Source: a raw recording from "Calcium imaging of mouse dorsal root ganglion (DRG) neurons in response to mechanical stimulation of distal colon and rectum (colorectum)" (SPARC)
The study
The authors image DRGs ex vivo, still connected to the colorectum, in warm Krebs solution. They stimulate the colorectum mechanically (distension, or fluid flow along the lining, called mucosal shear) and then chemically, to characterize its sensory neurons and map where they lie.

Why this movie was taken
It is one of many recordings made across ganglia, focal layers and stimuli, and was not chosen for what it shows. It films the T13 DRG of a male mouse, 22.8 weeks, zymosan group (treatment not explained in the record). The file name indicates mucosal shear; "Lyr2" is probably a focal layer. VGLUT2 sensory neurons express GCaMP6f, brighter when calcium rises. Only a small share of the neurons serve the colon. Top panel: widefield fluorescence, reduced in size. Bottom panel: the same field aligned, showing each spot's rise over baseline relative to its surroundings (black none, white 4%), lightly smoothed. It hides field-wide changes; focus shifts, movement or debris can light it up, and rings or crescents when tissue shifts are probably dust on the optics. 175 frames, listed as 0 to 34.8 s, one kept in 12, so brief events can be missed. The record's frame rate and pixel size do not fit this file; scale and stimulus onset are not recorded.

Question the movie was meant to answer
Does calcium change in any neurons of this ganglion during mucosal shear, and if so, where and when?

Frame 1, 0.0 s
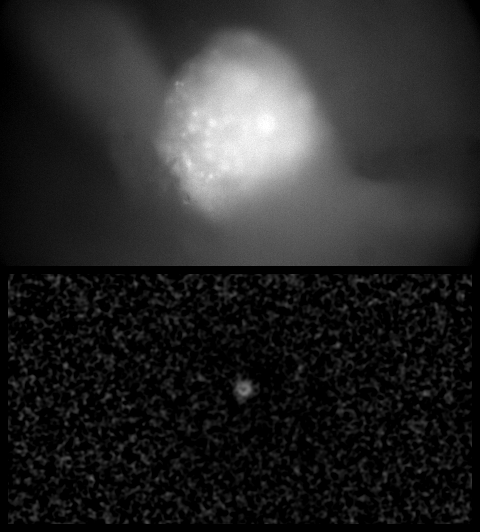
This ganglion holds the cell bodies of T13 sensory neurons, each sending one axon branch to the periphery and another to the spinal cord. Known physiology predicts that fluid shearing the colorectal lining opens mechanosensitive channels in some endings, and spikes travel up the nerve. When spikes invade a soma, voltage-gated calcium channels open and GCaMP6f brightens, rising within tens of milliseconds and fading over hundreds or longer. The experiment asks which VGLUT2 somata respond; few serve the colon, so most should stay quiet.

At the start, the ganglion glows against its dimmer nerve roots. Small, distinct somata lie in focus along one flank, their steady brightness reflecting resting calcium and expression level rather than firing; deeper cells blur into a haze. Those flank neurons show no increase above the grainy noise. The only clear signal is a modest ring with a dim centre in the middle of the ganglion, beside but not on its brightest round spot. A neuron whose cytoplasm but not nucleus carries the sensor could look like this, but the ring is wider than the focused somata, so it would probably be a defocused cell, or else dust exposed by tissue shift. Rising or fading in place would favour a neuron. With stimulus onset unknown, it cannot yet be called a shear response.

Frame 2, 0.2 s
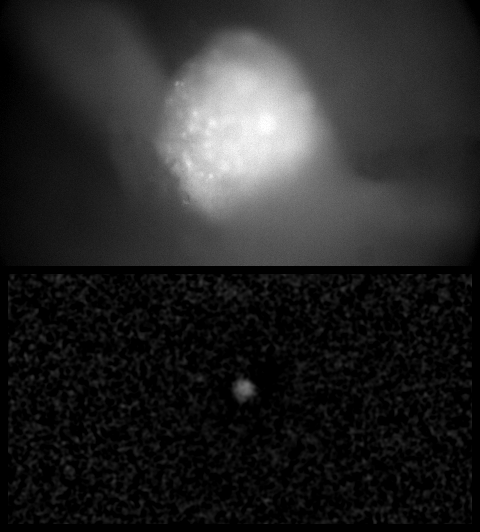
One neuron in the middle of the ganglion probably still holds its calcium above baseline, with no clear further rise. The signal stays in place at about the same strength and width, but its dim centre has filled in, leaving a soft, rounded patch. That weakens the earlier reading of a ring of sensor-filled cytoplasm around a dark nucleus, since a nucleus would not be expected to fill with sensor in 0.2 s. The hole was more likely noise or a speck, and the patch now better fits a whole soma blurred by lying below focus. Dust or a focus change is less likely but not excluded.

The in-focus somata along the flank show no convincing rise. One small point beside them, at a place with no bright resting soma, barely tops the grain and could be a trace of calcium in a dim cell. The mid-ganglion elevation is therefore the only clear one. Because it was present from the first frame, it could be ongoing firing or a response that began before the recording; a fade would help separate these from an artefact.

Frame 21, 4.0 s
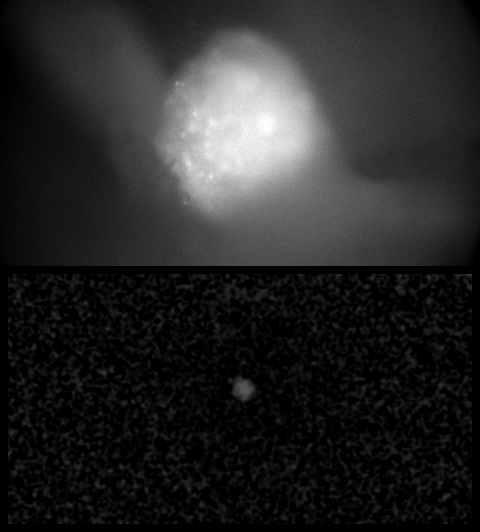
The mid-ganglion neuron probably keeps firing for the first few seconds and only then starts to clear its calcium. Its patch holds steady until about 3.2 s and then dims by nearly a fifth by 4.0 s, without moving, spreading or showing a fresh rise. This late start of a fade in place favours a soma whose calcium entry has just slowed. In DRG neurons generally, membrane pumps, exchangers and mitochondria remove calcium after a spike train, and large loads can take many seconds to clear. A GCaMP6f signal from one or a few spikes would not usually stay level for 3 s, so the listed timing suggests repeated spikes balancing removal until then, although the frame rate is uncertain.

Slow focus drift or tissue movement is a poor explanation so far, because the focused flank somata keep their contrast and position while this one site changes.

Those flank somata remain close to the noise, so no additional neuron is clearly recruited, and nothing yet marks a shear onset.

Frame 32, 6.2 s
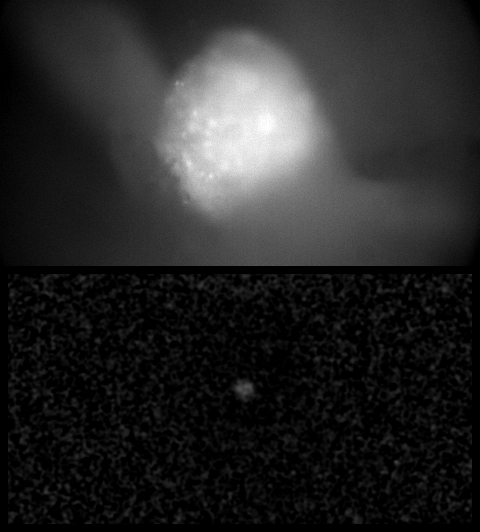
The mid-ganglion neuron, if the patch is one, still holds calcium above baseline and continues to clear it. By 6.2 s the signal has lost about a third of its early level, dimming across the whole patch while its width stays unchanged. A blurred soma would look like this as calcium falls throughout its cytoplasm. With no renewed rise in the sampled frames, there is no sign of a fresh spike burst.

The outline changes from sample to sample, at times narrowed or notched. A soma would not reshape this fast, so this is probably noise on a weakening signal. Dust revealed by moving tissue is unlikely, because the tissue hardly shifts and the patch stays a filled disc about as wide as the brightest round cell beside it.

The focused flank somata remain close to the noise, so no shear-evoked recruitment is visible.

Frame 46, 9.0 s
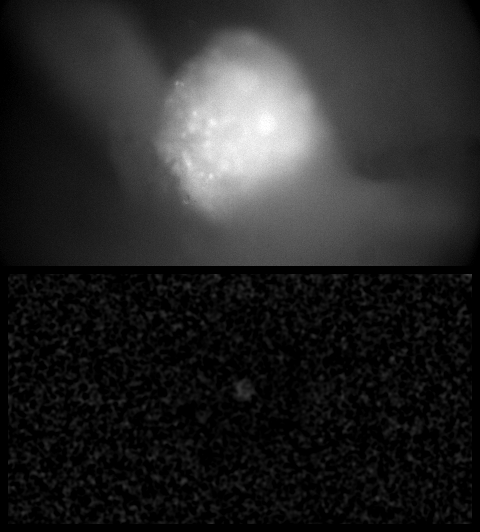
The mid-ganglion neuron, if the patch is one, goes on clearing its remaining calcium excess. Its signal falls by a little over a third between 6.2 and 9.0 s, in small steps with no clear rebound, and still stands about 1% above its surroundings. The patch stays in place and keeps about the same width. A blurred soma losing calcium throughout its cytoplasm would dim this way, whereas dust exposed by shifting tissue would more likely form a crescent or flip between bright and dark.

The smooth fall suggests that pumps and exchangers are outpacing calcium entry, with any firing stopped or sparse. Uniform bleaching should cancel against the surroundings, and focus drift is unlikely because the sharp flank somata and the bright round cell keep their contrast. The focused flank somata stay close to the noise, so no shear-evoked response is visible yet.

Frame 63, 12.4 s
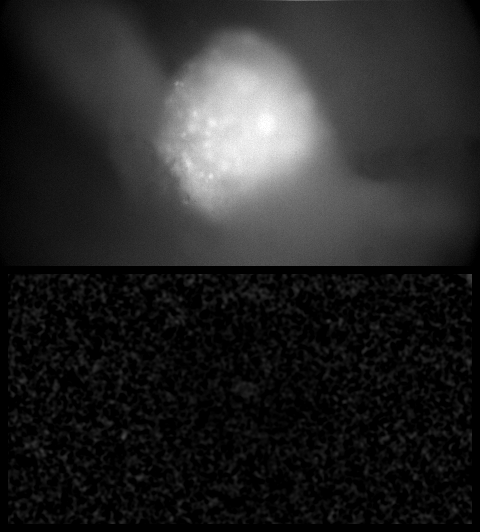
The mid-ganglion neuron, if the patch is one, has now cleared most of its calcium excess. Its signal holds through about 10 s, dims by 11 s, and then lingers at roughly a fifth of its early level through 12.4 s, always at the same site and with no rebound. The small step near 10.5 s is too close to the noise to mark a moment when firing stopped. A fall lasting about 9 s on the listed clock suits slow removal of a large calcium load, probably with mitochondria releasing stored calcium late in recovery, as described in other DRG neurons. Focus drift is unlikely while neighbouring cells keep their contrast. Black here means at or below the chosen baseline, so true rest is not proven.

The sharp flank somata show no clear rise, but a small faint point appears beside them from about 9.2 to 10.8 s, where a trace also stood at the start. It is weak, well under 1%, and could be sparse spiking in a cell that is dim at rest.

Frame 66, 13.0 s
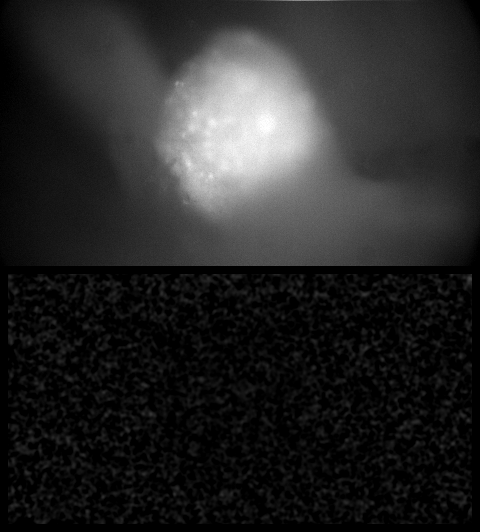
The mid-ganglion neuron, if the patch is one, is down to a calcium excess that can hardly be seen. Its last trace is still faintly present at 12.6 s, is doubtful by eye at 12.8 s and by 13.0 s cannot be picked out of the grain, although the fluorescence averaged over the whole soma-sized area is still slightly raised. Clearance therefore did not suddenly speed up or finish; the slow decline has dropped below what can be seen at any one spot.

How the decline ends can help separate the explanations. A soma pumping out calcium should level off as it nears rest, whereas focus drift could carry the signal straight on below baseline.

The in-focus flank somata also show no rise. No neuron in this layer is visibly responding now, either because shear has not begun or because none of these cells is driven by it.

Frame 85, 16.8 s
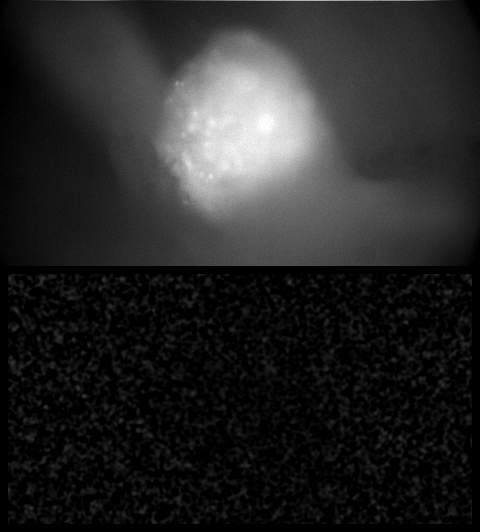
One small cell beside the focused flank somata may have fired briefly, while the rest of the ganglion stays quiet between 13.0 and 16.8 s. A faint point, slightly under 1% above baseline, builds by 13.8 s, peaks near 14.0 to 14.2 s and is nearly gone by 14.8 s. Alone it would be marginal, but the same place showed weaker traces at the start and near 10 s. In another recording of this field, probably during distension, a neuron at this place fires strongly, so a few spikes in a real cell are the likeliest reading. Nothing shows that shear caused them.

The mid-ganglion site loses its last excess by about 14 s and then levels off rather than falling on. A soma nearing rest should do this, so slow clearance is now favoured over focus drift.

Sparse spiking elsewhere could stay hidden, because light from deeper, out-of-focus somata adds to each neuron's baseline and shrinks its fractional rise.

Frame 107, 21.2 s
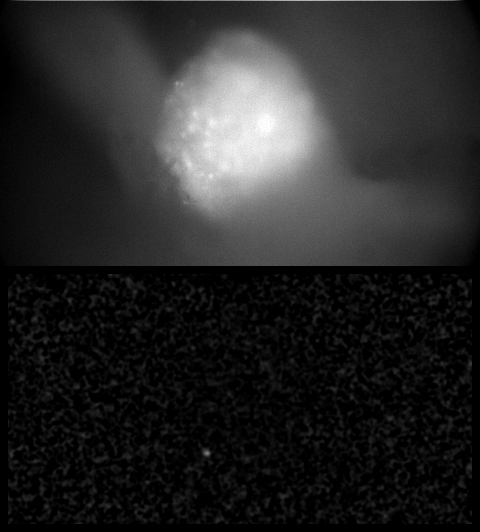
One neuron at the edge of the focused flank cluster has probably just fired, the clearest new rise so far in this recording. Its site stays within the noise through 20.4 s, then climbs from 20.6 s to a compact spot roughly 2% above baseline at 21.2 s. The spot is about as small as the focused somata, so the calcium probably rose in a single cell body in or near this layer, one that is dim at rest. A climb over about 0.6 s fits several spikes invading a soma and opening calcium channels, and haze from deeper cells would dilute the measured rise.

Tissue shift would probably light the edges of many bright somata together, yet the neighbours stay quiet, so movement is less likely, though drifting debris could still make one spot. A fade in place would support a neuron. Shear may have driven it, but spontaneous firing is equally possible without a known onset.

The mid-ganglion site shows no rebound. A broad area near the brightest round cell is faintly raised from about 17 s, by well under 1%; defocused neurons could do this, but it is too weak and slow to call a response.

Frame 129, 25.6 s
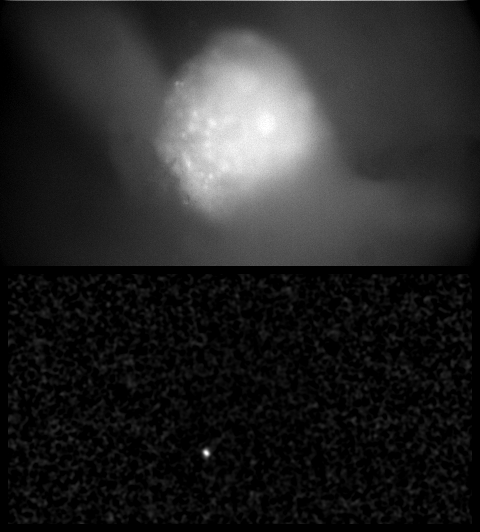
The flank neuron has fired again, this time much more strongly, before its first calcium load was fully cleared. The first rise peaks at 21.4 s and fades in place, but settles near 1% from 22.6 to 23.2 s. Calcium then climbs for about 1 s and reaches a plateau at 24.4 s that lasts through 25.6 s. This fade and return at a fixed site makes a neuron much likelier than drifting debris.

The first event fits a few spikes, whose calcium is largely removed within a second or so. The residue before the second climb could be calcium still being cleared or sparse continued spiking. The plateau goes beyond the 4% display limit; the fluorescence itself stands 5 to 6% above baseline with no clear decline. In lumbosacral colorectal neurons, GCaMP6f separates single spikes at up to about 4 Hz and fuses them into a raised level at 8 Hz (PMC6513768). The plateau therefore suggests continued firing, although the sampling here is too sparse to count spikes.

Only this cell rises clearly, as expected if few somata here serve the colon. Shear is a plausible cause, but without a known onset, spontaneous bursting remains possible.

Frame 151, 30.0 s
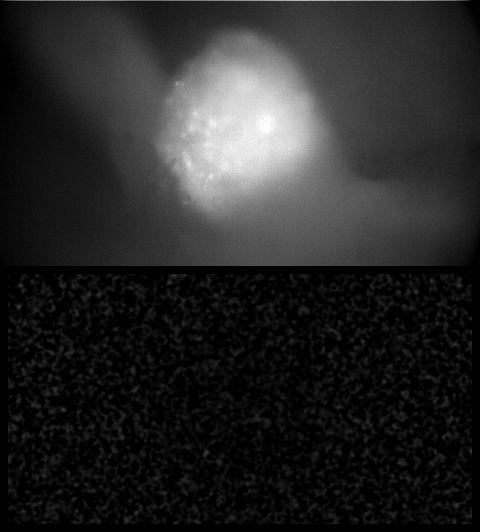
The flank neuron has probably stopped firing, or nearly so, and is clearing its calcium load. Its fluorescence stays 5 to 6% above baseline through about 26.4 s, falls to roughly half of that by 27.8 s and is only a trace, under 1%, by 30.0 s. The decline is fixed in place and without rebound, steep at first and then slower. Recovery of this shape is expected when calcium channels close after a spike train and pumps, exchangers and mitochondria remove what entered, with GCaMP6f unbinding adding some delay. A rise, a plateau of about 2 s and then this decay strongly favour a burst in one soma over debris.

A second, much weaker event appears while the first cell is still on its plateau. A small spot near the ganglion's edge, roughly a third of the ganglion's width away, rises by 1 to 2% at 25.8 to 26.0 s, fades by about 27 s and flickers near 28.2 s. It fits a brief discharge in another neuron, though a single short event could still be debris.

The immediate neighbours of the flank neuron stay quiet. Its burst could have ended because shear stopped, the ending adapted, or spontaneous firing paused.

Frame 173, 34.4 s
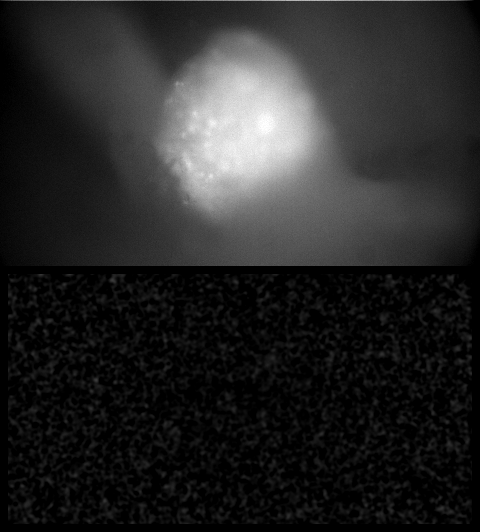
The flank neuron has returned to a calcium level that cannot be told from baseline, and it does not fire a detectable third burst. Its trace at 30.0 s sinks into the grain within the next second or so and stays close to the noise through 34.4 s. The visible decay therefore took about 4 to 5 s on the listed clock, as expected if pumps and mitochondria finish clearing a spike-train load while calcium channels stay mostly closed. The neighbouring flank somata stay quiet.

Near the brightest round cell, the faint, diffuse area that was raised around 17 to 21 s and then subsided brightens again from about 30.5 s and persists through 34.4 s. The change is local but well under 1%. Defocused neurons could be taking up a little calcium, yet it is slow and too weak to call a response.

The movie thus supports two calcium events in one small flank neuron, plus weaker candidates elsewhere. Without a known onset, it cannot show that shear caused them.

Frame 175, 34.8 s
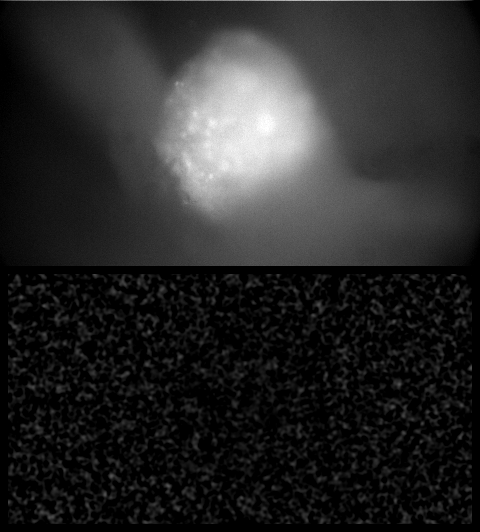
No neuron in this layer visibly changes its calcium in the last 0.4 s, so the ganglion ends the recording quiet. The flank neuron that fired twice shows no third rise, as expected if its calcium channels stay mostly closed. At 34.8 s the grain strengthens everywhere, even over areas without ganglion, so it is not neuronal activity; the smoothing probably has fewer frames to average at the end. A short arc among the flank somata barely exceeds that grain and is not a response. The diffuse patch near the brightest round cell is still faintly present at 34.6 s and then lost in the noise, so its last change cannot be read as calcium clearance.

The movie's best answer is therefore two calcium events in one small flank neuron, a weak one peaking at 21.4 s and a stronger, sustained one from 24.4 s. The early mid-ganglion patch was probably a second, defocused neuron, and brief weak rises at two other small sites are possible further activity. Linking any of these to shear would need the stimulus time, and ideally the same cell responding to repeated trials.

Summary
T13 sensory neurons carry signals from the periphery to the spinal cord. When spikes invade a soma, calcium channels open and GCaMP6f brightens; pumps, exchangers and mitochondria then restore calcium. That mechanism is known from other work; this movie shows only its fluorescent result, on an uncertain clock.

From 0 s, one soft patch in mid-ganglion stood about 2% above baseline. It held until about 3.2 s, dimmed in place without changing width, and levelled off after about 14 s. It is probably a defocused soma clearing a calcium load, because neighbouring cells kept their contrast and the tissue hardly moved. A cell beside the focused flank somata showed faint traces at the start, near 10 s and, most clearly, at 14 s. From 20.6 s, one small neuron at the edge of the flank cluster rose, by 2 to 3% at 21.4 s, and fell to about 1%. It rose again from 23.4 s to 5 to 6%, held from 24.4 to about 26.4 s, probably during a spike train, fell to about half by 27.8 s and to a trace by 30.0 s. During that plateau a small spot near the ganglion's edge rose by 1 to 2% for about 1 s.

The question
The movie answers this partly. Calcium very probably changed in one flank neuron: weakly around 21.4 s, then strongly from 24.4 to 26.4 s, with recovery by about 31 s. The 25.6 s frame shows it best, while at 13.0 and 34.8 s the site is quiet. The mid-ganglion patch (0.0 and 6.2 s frames) is a probable second neuron, already high when filming began. The spot near the ganglion's edge (26.0 s) and the flank point (14.2 s) are possible further cells. The movie cannot show that any of these signals arose during shear, because stimulus onset is unknown and nothing in the frames marks it. Brief events, sparse firing and neurons in other layers could have been missed.

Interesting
1. The flank neuron stayed quiet in another recording of the same field, probably during graded distension, whereas the faint flank point lies where a neuron fired strongly in that recording. Lumbosacral colorectal afferents include mucosal neurons, which answer shear but not distension, and muscular-mucosal ones, which answer both (PMC6513768). The two cells could belong to these classes, but I have low confidence without stimulus times. Repeated shear and distension with recorded onsets, and no-flow controls, would test this.

2. The flank neuron rose without visible rises in its immediate neighbours; the weak coincident spot lay about a third of the ganglion away. Colonic inflammation in mice raised dye coupling between DRG neurons from 0.7% to 12.1% of cells (PMC4602093). No local spread is evident here, although weak coupling could hide in the noise. Comparing zymosan and control ganglia, with and without a gap-junction blocker, would test it.

3. The mid-ganglion signal halved in about 5 s once it began to fall, against roughly 1.5 s for the flank neuron. Somata may differ in calcium load or mitochondrial buffering, or firing may have wound down gradually. I am fairly confident of the difference but not of its cause. Matched spike trains, with mitochondrial uptake blocked, would test the mechanism.

